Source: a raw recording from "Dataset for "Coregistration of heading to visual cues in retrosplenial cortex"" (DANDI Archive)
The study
The authors use two-photon calcium imaging in awake head-fixed mice inside a round, air-floated chamber with visual cues on its wall, and ask how retrosplenial cortex aligns the sense of heading with visual landmarks. Local excitatory neurons, or axons arriving from anterodorsal thalamus or higher visual areas, were imaged.

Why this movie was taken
It is one of many recordings made to compare activity with heading. A motor turns the chamber, wall and floor, around female mouse SKKS103 (Slc17a7-Cre; Cre-dependent GCaMP7b virus in visual areas AM/PM). This is the first rotation block, lit according to the protocol. Labelled axons are imaged in retrosplenial cortex; stray labelled cell bodies or dendrites may show. Left: fluorescence, brighter when calcium rises. Right: dF/F against each pixel's 25th percentile, -29% (black) to +234.7% (white), lightly smoothed. Pixels are 1.09 µm; each panel is about 390 µm wide. The 59.6 s excerpt has 150 frames, each averaging 4 raw frames, about 0.4 s apart assuming 10 raw frames/s (the file states about 20). Heading starts at 337 degrees; full turns end at 21.4 and 42.2 s. Cue positions are not recorded. Sideways motion was corrected; focus shifts remain and can change the whole field.

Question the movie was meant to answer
Does calcium activity in these axons vary with heading relative to the chamber, and if so, where and when?

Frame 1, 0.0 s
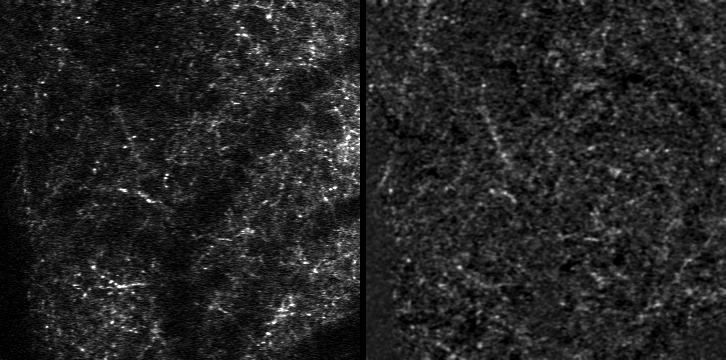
Axons of excitatory neurons in visual areas AM and PM run through retrosplenial cortex here, carrying visual information to a region that combines landmarks with the sense of heading. When a spike invades an axon, voltage-gated calcium channels open, most importantly at the boutons, where calcium triggers glutamate release. GCaMP7b binds that calcium and brightens, then fades over hundreds of milliseconds or longer, so it reports recent firing rather than single spikes. The bright puncta are probably boutons, strung along thin axon segments, and the dark branching bands are probably shadows of blood vessels at the surface.

Turning the chamber should sweep its cues across the mouse's visual field. An axon driven by a particular view should therefore become active at a similar heading on each turn, whereas drive by arousal or movement need not repeat this way.

At the starting heading, 337 degrees, most of the axon population sits near its baseline. A straight process about 80 µm long and a short curved one just beyond its end are modestly raised in dF/F, so calcium is probably elevated along them. The densest puncta are bright in fluorescence but mostly not in dF/F, which suggests strong labelling rather than strong activity. One frame cannot yet show heading tuning.

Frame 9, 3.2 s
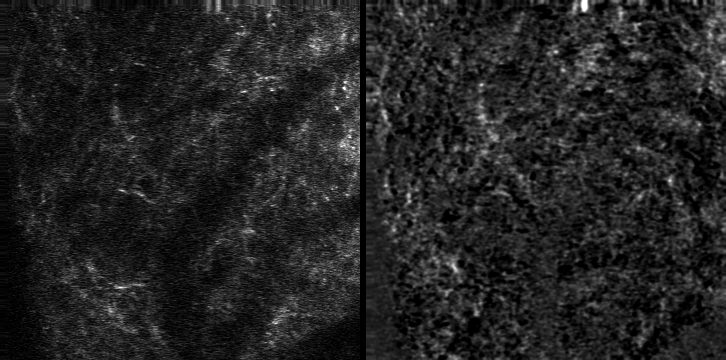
The axon population has not clearly changed its firing. The brain itself has probably moved, most likely because the mouse ran, braced or shifted posture as the chamber turned. From 2.8 s, and strongly at 3.2 s, boutons across the field dim together and blur into haze while different processes come into view. Synchronous silencing would dim boutons in place, so this fits tissue sliding out of the focal plane. The dark patches and new bright threads in dF/F at 3.2 s therefore cannot be read as calcium changes.

Before that, between 1.2 and 2.0 s, a few thin axon segments brighten for one or two frames while neighbouring boutons stay sharp. These are plausible brief bursts of firing in individual axons, though small. The long straight process stays raised through 2.8 s, while an average turning rate would carry heading roughly 45 degrees. That argues against narrow heading tuning, and a slight depth difference could also explain its raised signal.

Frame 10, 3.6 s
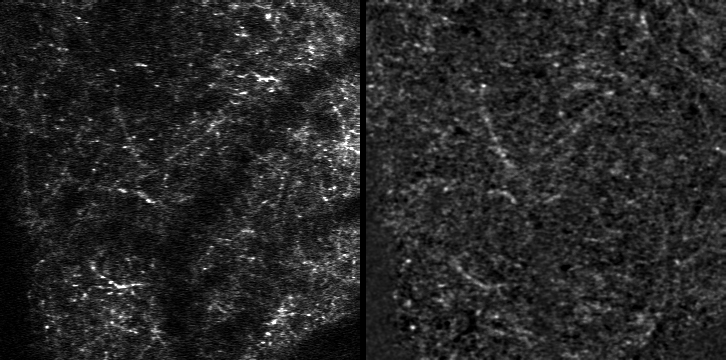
The brain has settled most of the way back towards its earlier depth, and the axon population looks much as it did before the movement. Within one 0.4 s step, boutons across the field sharpen in their old positions while the patchy dF/F flattens towards baseline. A return this synchronous fits a brief displacement of elastic tissue, probably as the mouse stopped bracing or stepping, rather than many axons resuming firing together.

Some thin processes still stand out: the long straight one, the short curved one beyond its end, and a faint diagonal thread beside the large vessel shadow that was not distinct at 3.2 s. Calcium may be elevated in them, but a small remaining depth offset could also bring them into focus. The straight process also stayed visible while most boutons blurred, so it may lie slightly off the usual plane, which strengthens the depth explanation for its raised signal. Heading tuning cannot be judged from this interval.

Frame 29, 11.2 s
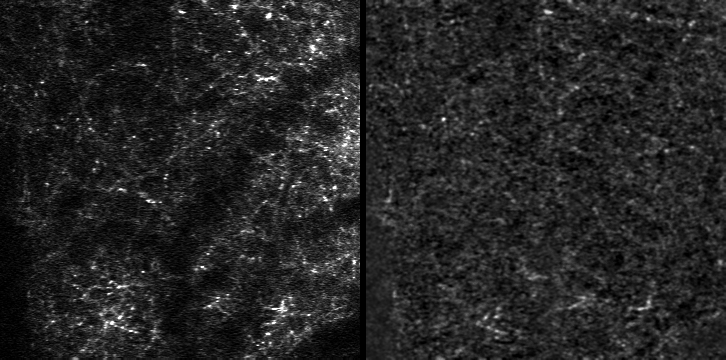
Different fibres stand out one after another while most of the axon population stays near baseline. The long straight process is strong to 6.4 s, then declines gradually and is faint by 8.8 s; the curved one beyond its end falls more slowly and is still weakly raised at 11.2 s. A fine tuft near the brightest row of boutons rises around 6.0 to 8.8 s and later fades, and a long thread crosses toward the straight process at 7.2–7.6 s. From about 8.0–8.8 s, short segments flanking the lower vessel shadow brighten and persist to 11.2 s, as a group of boutons on one newly active axon might.

The brain also moves at 6.4 s: boutons blur together and recover by 7.2 s. The straight process begins its decline just after this, so slow settling in depth could account for its loss as well as for some exchange of thin fibres. From 7.6 s boutons stay sharp, so the brightening by the lower vessel is easier to read as calcium. Its onset falls at a heading near 100–110 degrees. If heading drives it, it should reappear near 29 s.

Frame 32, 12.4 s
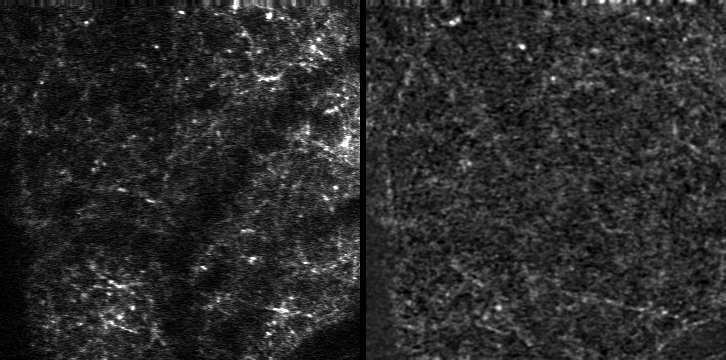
The brain has probably moved again, so most of this change says little about axon firing. At 11.6 s the boutons are still sharp in their earlier pattern. By 12.0 s, and more clearly at 12.4 s, many small boutons across the field fade together while other puncta and threads appear. The streaked upper edge, where motion correction ran out of image, independently shows that the tissue also slid sideways. The displacement is milder than at 3.2 s: the brightest bouton row and some central segments remain recognisable. A postural adjustment or a step is a likely cause.

The best candidate for real calcium entry comes earlier: at 11.6 s the segments flanking the lower vessel shadow join into a broken line, perhaps one active axon, while nearby boutons stay sharp. That line fragments as the tissue shifts, and the smoother thread near it at 12.4 s may be a different fibre. Two compact spots that appear at 12.0 s and persist could likewise be newly focused boutons. None of this establishes heading tuning.

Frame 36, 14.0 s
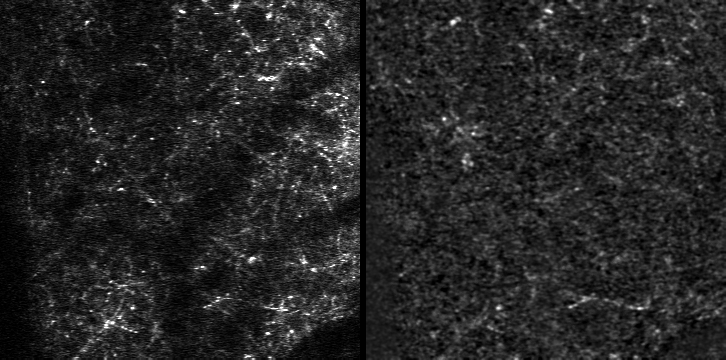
The tissue settles again, and a few axons now look genuinely active against a mostly quiet population. By 12.8 s boutons across the field are sharp in their old places and the streaked edge is gone, so elastic recoil explains that step. After it, the axon flanking the lower vessel shadow re-forms as the same kinked line and is strongest at 14.0 s. Its return in place supports one fibre with raised calcium since about 8.8 s, which at the average rate covers roughly 90 degrees of turning.

A tight group of boutons within about 20 µm, probably on one terminal branch, brightens to a peak at 13.6 s, with scattered puncta just beyond it still raised at 14.0 s. One of the puncta bright at 12.4 s instead fades gradually with its neighbour, which fits either decaying calcium or slow refocusing. A short curved process appears only at 13.2–13.6 s. Thin fibres still exchange slightly, so residual depth drift remains possible; repetition on the next turn is the test.

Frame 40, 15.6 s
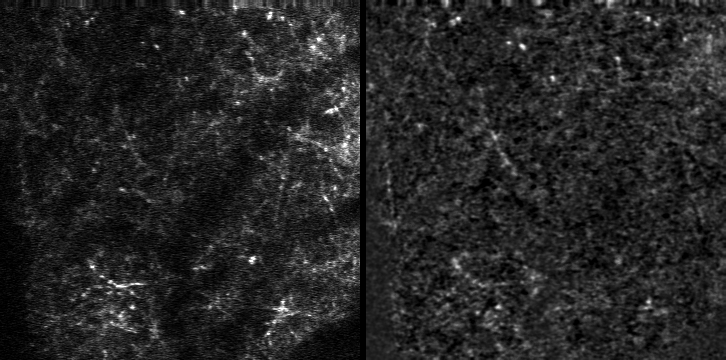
Two or three axon branches carry on with plausible calcium signals until 15.2 s, then the brain moves and interrupts the reading. The kinked axon flanking the lower vessel shadow stays raised, in place, through 15.2 s while surrounding boutons remain sharp. Its elevation has lasted about 6.4 s, or roughly 120 degrees of recorded heading, so any tuning is broad; sustained arousal or a small focus offset could also explain it. The small bouton group that peaked at 13.6 s instead fades over a second or two, as expected when firing stops, calcium is cleared and GCaMP7b unbinds it.

At 15.6 s boutons blur together and the streaked upper edge returns, so the tissue has shifted sideways and in depth, probably with another postural adjustment or step. In that one frame the long straight process from the first seconds reappears in its old place. A fibre that returns only when the tissue is displaced lies off the present focal plane, so its earlier disappearance was probably depth drift at least in part, rather than an axon falling silent. The kinked axon dims in the same step, so its loss does not show that firing ended either.

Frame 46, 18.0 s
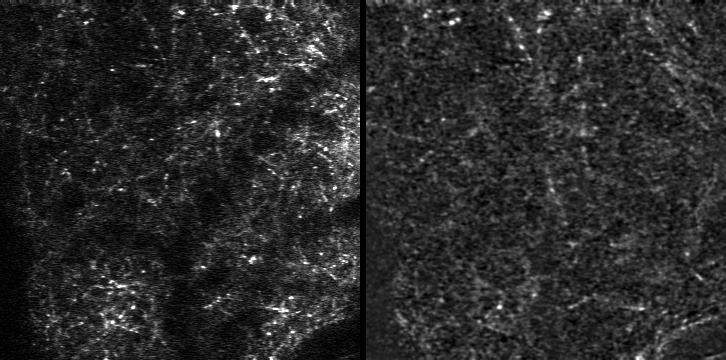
Several axons fire together in a brief burst here, the clearest event so far. The tissue recoils by 16.0 s, and boutons stay sharp at 16.4 and 16.8 s. In the 16.4 s frame three fibres brighten at once: an upright axon beside the large vessel shadow, with evenly spaced varicosities along roughly 80 µm; an oblique beaded segment below it; and a short segment near the upper edge. Their shared, abrupt onset while neighbouring boutons hold still fits spikes opening calcium channels at the boutons. They may be branches of one axon or separate axons with common drive. A beaded line running down from the upper edge is brightest now too, but it has been building since about 12 s, so it is probably a different fibre.

Onset comes at a heading near 255 degrees, so heading-driven axons should repeat it near 37–38 s. Movement or arousal is an alternative, since the brain shifted at 15.6 s and does so again at 17.2–17.6 s. The upright axon stays visible through that shift and is weaker at 18.0 s, but bright vessel margins there suggest the tissue has not fully returned.

What looks like the kinked axon reappears at 16.0 s, supporting lost focus, rather than silence, at 15.6 s.

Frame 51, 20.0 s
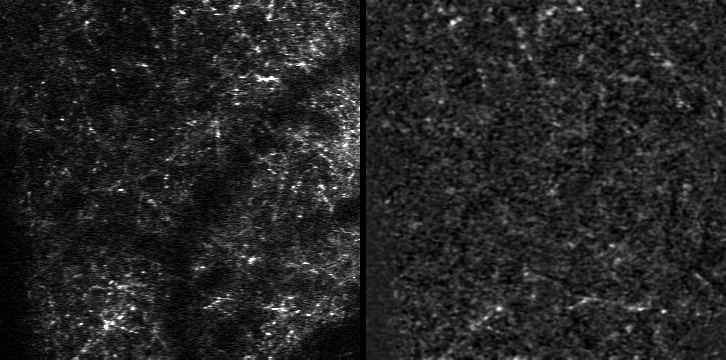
The brain settles, and axons that fired around 16.4–16.8 s quiet down while one nearer the lower vessel shadow stays active. The bright vessel margins at 18.0 s are nearly gone by 18.8 s, consistent with elastic recoil. Boutons remain recognisable in place afterwards, so later changes are easier to read as calcium. The upright beaded axon falls to about a third of its peak by 20.0 s, and the oblique segment below it declines in step. A bouton pair that stands out at 18.4 s belongs to that segment and was brighter at 16.8 s; it dipped while the tissue was displaced, so this is no new burst. Decline over a few seconds is expected once firing stops and calcium is cleared. The beaded line from the upper edge outlasts both.

A lone bouton farther up is different: it is dim at 18.4 s, peaks at 19.2 s and fades within about a second, probably a brief separate burst.

The kinked axon is more continuous from 18.8 s onward. If it has been active since 8.8 s, apart from movement gaps, that spans about 200 degrees, arguing against narrow tuning. Broad heading tuning predicts a drop during the early part of the next turn; arousal or a depth offset does not.

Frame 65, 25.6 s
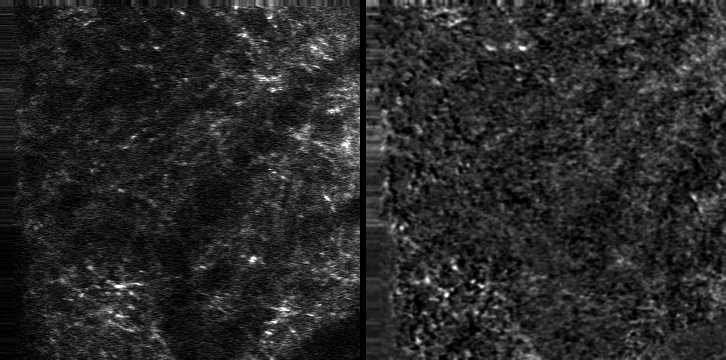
The kinked axon by the lower vessel shadow stays active into the second turn, and then another brain movement interrupts the reading. It dims at 20.4–20.8 s as boutons soften together in a brief displacement, but is back to its former strength by 22.0 s and still close to it at 24.0 s; only a modest weakening shows by 24.8 s. The clear early-turn drop predicted by heading tuning is therefore missing. Activity since 8.8 s now covers nearly 300 degrees, which fits a slow state signal such as arousal, or a fixed focus offset, better than a preferred heading.

At 22.0 s a straight thread about 70 µm long brightens, then largely fades by 22.8 s. It lies more than 100 µm from the straight process of the first turn, so it is a different fibre and no repeat. A small branched cluster near the dense boutons is also strongest at 22.0 s and declines, probably calcium clearing after firing.

By 25.6 s boutons blur together and two edges are streaked, so the tissue has shifted sideways and in depth, probably through movement or bracing. The axons lost in that step need not have fallen silent.

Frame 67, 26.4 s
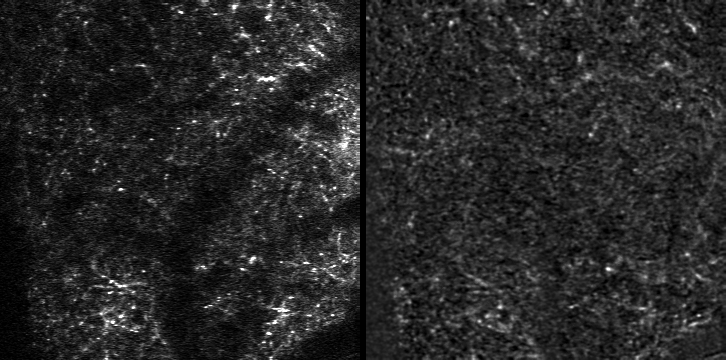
The brain is returning to its usual position, so most of this recovery is mechanical and does not show axons resuming firing. The sideways shift resolves first: the streaked edges are gone by 26.0 s while many boutons remain blurred. Boutons then sharpen across the field by 26.4 s. Recovery in two steps suggests that depth settles later than sideways position, probably as the mouse relaxes its posture. The two bright puncta near the upper edge at 25.6 s disappear during the return, so they were probably fibres brought briefly into focus.

Near the densest bouton row, two neighbouring puncta are modestly raised at both 26.0 and 26.4 s despite the refocusing; calcium may be elevated there, but the evidence is weak. Other short segments and spots appear only at 26.4 s.

The heading now should roughly match that at 5.2 s, when the long straight process was raised. No comparable process stands out now, which weakens heading tuning for it, although residual depth offset could hide it.

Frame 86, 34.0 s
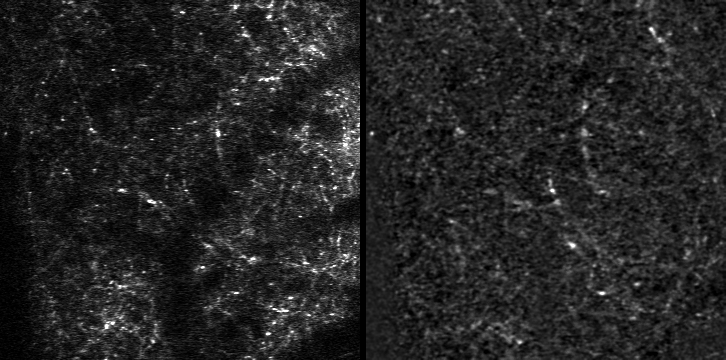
A few fibres near the large vessel shadow fire strongly, and then the axons of the 16.4 s burst fire again at a different heading. By 28.8 s a straight process roughly 90 µm long brightens in line with a short kinked segment, while the densest bouton row stays sharp. At 29.2 s a curved fibre joins it to form a fork, and by 30.4 s the curved one outlasts the straight. They may be separate axons; spikes normally invade both branches of one axon. All decline over the next seconds, as expected when calcium is cleared.

The kinked segment lies where the short curved process was raised in the first seconds, so that fibre has returned. In the first turn, however, it was already raised from 337 degrees and showed no clear onset at this heading, near 90–100 degrees. The kinked axon beside the lower vessel shadow, a different fibre, keeps weakening through the headings at which it first brightened. Neither fibre repeats its onset.

At 34.0 s the upright axon, the oblique segment and the third fibre from 16.4 s all brighten within one frame while surrounding boutons stay sharp, so refocusing is unlikely. Heading is now near 189 degrees, against 255 before. This shared burst is not locked to heading.

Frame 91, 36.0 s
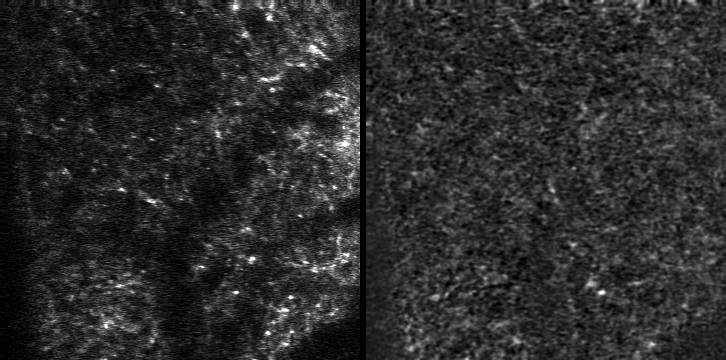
The axons that burst at 34.0 s fall quiet, and then another brain movement interrupts the reading. The upright beaded axon stays in place and near full strength at 34.4 and 34.8 s while boutons around it are sharp. It weakens by 35.2 s with boutons still sharp, as expected when firing stops and calcium is cleared.

Beside the large vessel shadow, the oblique segment and the puncta beyond it line up as a broken fibre, still clear at 35.2 s. This is the segment that fired with the upright axon at 16.4 s and again at 34.0 s, and it declines with it. The kinked axon of the first turn lies nearer the lower vessel and has faded close to baseline. At the matching headings of the first turn, about 13–14 s, the oblique segment and the upright axon were both silent, so these headings do not drive them reliably. Two neighbouring boutons farther along become clearer from 34.8 s and remain at 36.0 s.

Boutons soften at 35.6 s, then blur with a streaked upper edge at 36.0 s, so the last losses are probably tissue displacement.

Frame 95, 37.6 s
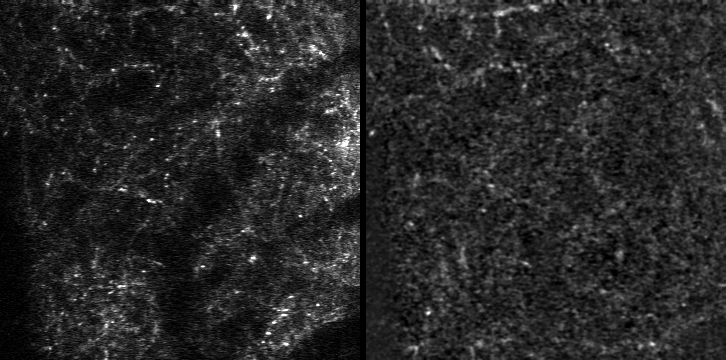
At least one axon near the upper edge probably fires here, but not as a repeat of the first turn. Sideways displacement shows as streaking along another edge at 36.4 s, and by 36.8 s boutons are sharp again. A beaded, branching line, partly visible at 36.4 s, is strong at 36.8 and 37.2 s and weaker by 37.6 s, which fits calcium entering its varicosities and then being cleared. A second process at the edge gains a side branch at 37.2 s that outlasts it.

Recorded headings are about 238–246 degrees at 36.8–37.2 s. At the same headings in the first turn, near 15.5–16 s, this line was at baseline, and the burst that followed at 16.4 s was in other fibres. Those fibres in turn show no fresh rise through 37.6 s, when heading has come back to about 255 degrees, so the repeat predicted for them fails.

Movement or arousal could have driven the branching line, since it appears during the jolt. The bouton pattern also does not return fully to what it was before the movement, even far from this line, so the tissue may have settled at a slightly different depth and exposed it.

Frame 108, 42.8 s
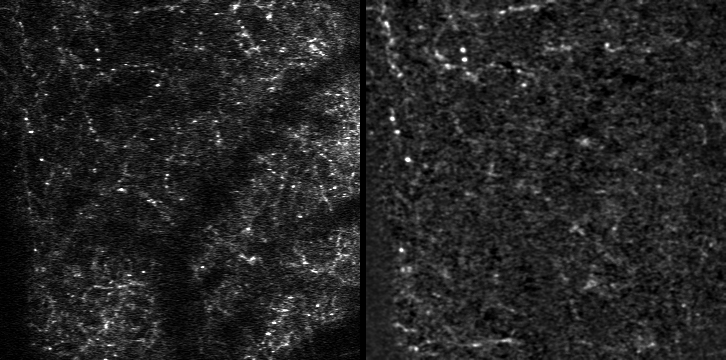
One long axon probably becomes active and stays active as the second turn ends. At 38.4 s, just after a brief blur at 38.0 s, a row of separate boutons brightens along the edge opposite the dense labelling. An upper segment joins by 39.2 s and more boutons lower down by 42.0–42.8 s, as expected if repeated spikes keep calcium raised in its varicosities. The signal lasts at least 4.4 s, about 75 degrees. At the matching heading of the first turn, near 17.4 s, these boutons were at baseline, as they were throughout the movie until now, so this is not a repeat.

The branching line that seemed to decay at 37.6 s strengthens again at 38.4–39.2 s, so that dip reflected blur rather than the end of its activity. A bouton pair beside it is faint at 41.6 s and strong from 42.0 to 42.8 s, probably a newer burst.

A change of depth remains a serious alternative. Across the field the boutons have settled into a somewhat different pattern since 36–38 s, and the long axon appeared with that change. Its strong, persistent signal could therefore combine raised calcium with better focus. Processes at the upper and lower edges also strengthen together at 42.0 s.

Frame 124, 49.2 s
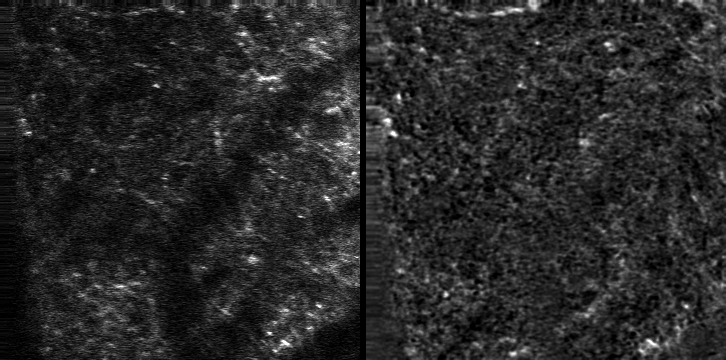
The axons of the earlier shared bursts fire a third time, and the long axon from the second turn stays active. At 45.6 s the upright axon beside the large vessel shadow, the oblique segment below it and the fibre near the upper edge brighten together in one frame while boutons are sharp. They then fade over about two to three seconds and are weak by 48.0 s, as expected when calcium is cleared. The positions match those of 16.4 and 34.0 s, but the headings do not: about 255, 189 and now 24 degrees. This is the clearest real activity in the movie, and it argues that something other than heading, perhaps internal state or another shared input, drives these axons. A short curved segment beside the upright axon persists from about 43.6 s.

The long axon's separate boutons remain raised in place through 48.0 s, about 9.6 s or 160 degrees, which argues against narrow tuning; arousal or a focus offset remain possible. The branching fibre beside it is strongest at about 44.0 s and weakens by 46.0–48.0 s.

The brain moves mildly at 43.2 and 46.4 s. At 48.8–49.2 s boutons blur and edges streak, so losses there need not mean silence.

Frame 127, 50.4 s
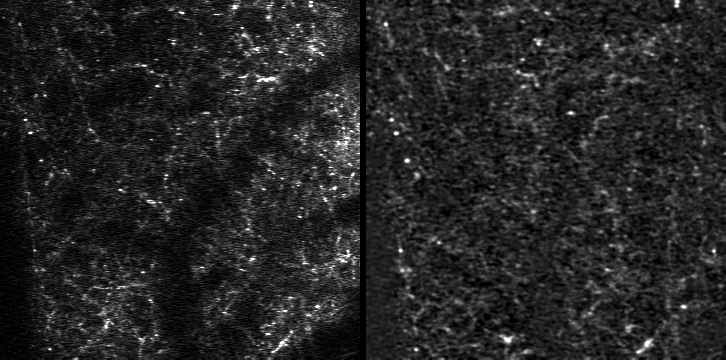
The brain settles within one 0.4 s step, and the long axon active since the second turn still appears raised. By 49.6 s the streaking has gone and boutons are sharp, fitting elastic recoil. That axon's boutons return in place and hold through 50.4 s, so what dimmed at 49.2 s was probably defocused, not silent. If its activity is continuous, it spans 12 s, or about 185 degrees of recorded heading, which makes sustained arousal or a fixed focus offset more plausible than narrow heading tuning.

A smooth, curved fibre nearly 200 µm long shows in its lower part at 49.6 s, is most complete at 50.0 s and weaker by 50.4 s. The same fibre was already outlined at 47.6 s, and its signal has crept upward over many seconds. At the matching headings of the first two turns, near 7.3 and 28.4 s, it was absent, so it is no repeat. Slow emergence with brief flickers fits a fibre drifting through the focal plane better than bursts of firing.

A lone bouton, faint at 49.6 s, stays bright afterwards, a better candidate for new calcium entry.

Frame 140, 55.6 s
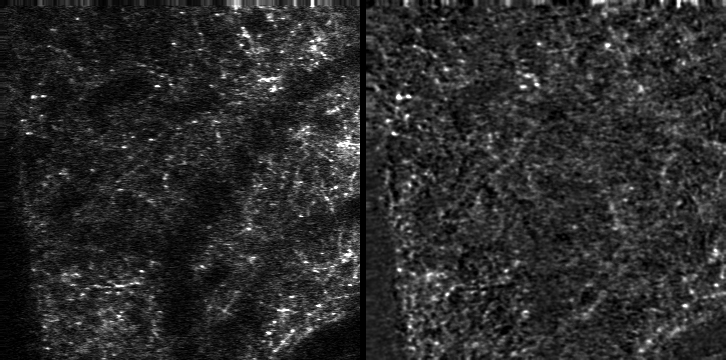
The long axon active since the second turn stays raised to about 52.8 s, after which tissue movement obscures it. At 52.8 s its lower boutons are joined by a smooth curved segment, supporting the view that they belong to one fibre. If continuous, its signal has lasted over 14 s, about 210 degrees of recorded heading, so narrow heading tuning is unlikely. At 53.2–53.6 s boutons blur and an edge streaks. As the tissue settles by 54.4 s, the axon's boutons reappear in place at roughly half their earlier strength, so it has not simply fallen silent; a new depth or weaker firing could each explain the drop.

Beside it, a bouton absent at 50.4 s appears by 52.0 s, strengthens by 54.0 s and persists, with a close neighbour, to 55.6 s. This may be new calcium entry, though refocusing could contribute. The lone bouton noted at 50.4 s fades gradually, as expected when calcium is cleared.

The long curved fibre seen at 50.0 s returns, partial at 52.8 s and clear again at 54.4–54.8 s. Its headings then, near 92 and 150–157 degrees, differ, which again suggests drift through focus. By 55.6 s the upper edge streaks, so newly visible lower fibres are probably refocused.

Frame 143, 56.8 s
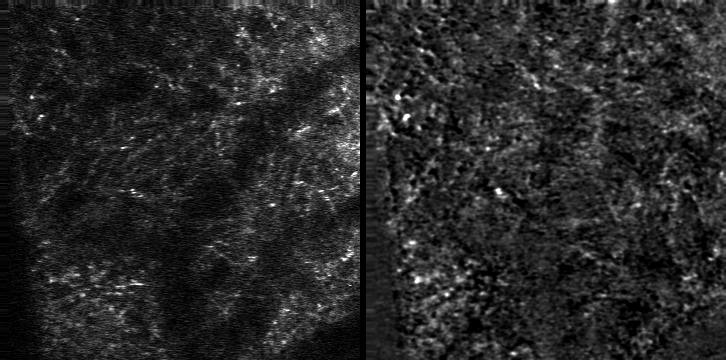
The brain keeps moving, so axon firing is largely unreadable over this interval. Boutons are blurred at 56.0 s, sharpen briefly at 56.4 s and smear again at 56.8 s, and one side edge stays streaked, so the tissue probably shifts repeatedly as the mouse steps or braces.

At 56.4 s a curved beaded fibre beside the dense labelling looks strongly raised, but dark twins run alongside parts of it in dF/F. Fibres displaced a few micrometres from their usual positions would produce such pairs without any calcium entry. A compact bouton cluster near mid-field is a better candidate: it emerges at 56.0 s, peaks at 56.4 s and is only slightly weaker at 56.8 s despite the smearing, although refocusing remains possible.

These movements come at headings of about 180–195 degrees, whereas those at 15.6 and 36.0 s came near 240 and 223 degrees, and others are scattered through both earlier turns. The movie therefore gives no good sign that the mouse moves at a particular heading. Even so, axial shifts of a few micrometres can mimic activity in structures as thin as boutons (PMC7318612), so movement remains the main confound.

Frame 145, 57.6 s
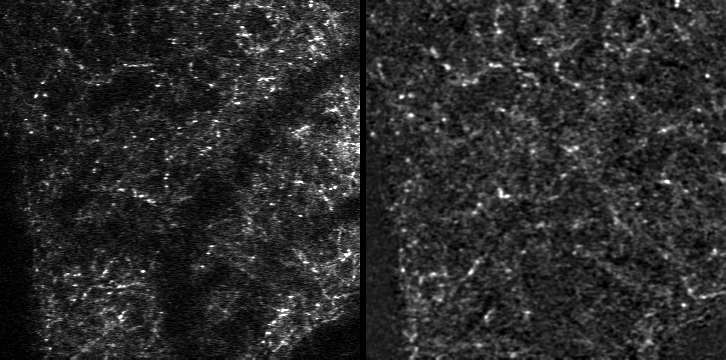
The brain settles again, and the branching line below the upper edge brightens once more, though its heading does not match. The sideways slip resolves by 57.2 s, and boutons sharpen across the field by 57.6 s, again with depth apparently recovering more slowly. In that last step, a kinked line over 100 µm long, faint in fluorescence at 57.2 s, becomes clearly raised in dF/F along the margin of a dark vessel shadow.

It overlies the branching line first raised at 36.8 s, so it is probably the same axon. Recorded heading is about 211 degrees now and was about 238 then. At both of these headings in the first turn, near 14 and 15.3 s, the line was dark, and the burst at 16.4 s belonged to other fibres. What its two onsets share is a brain movement just before, so movement-linked activity or a depth change is likelier than heading. Fibres near the lower and side edges also emerge together here, which favours refocusing.

The compact mid-field bouton cluster is more convincing: from its peak at 56.4 s it declines steadily in place through blur and recovery, ending as a small, sharp, bent group. That is how calcium clearing after a burst would look.

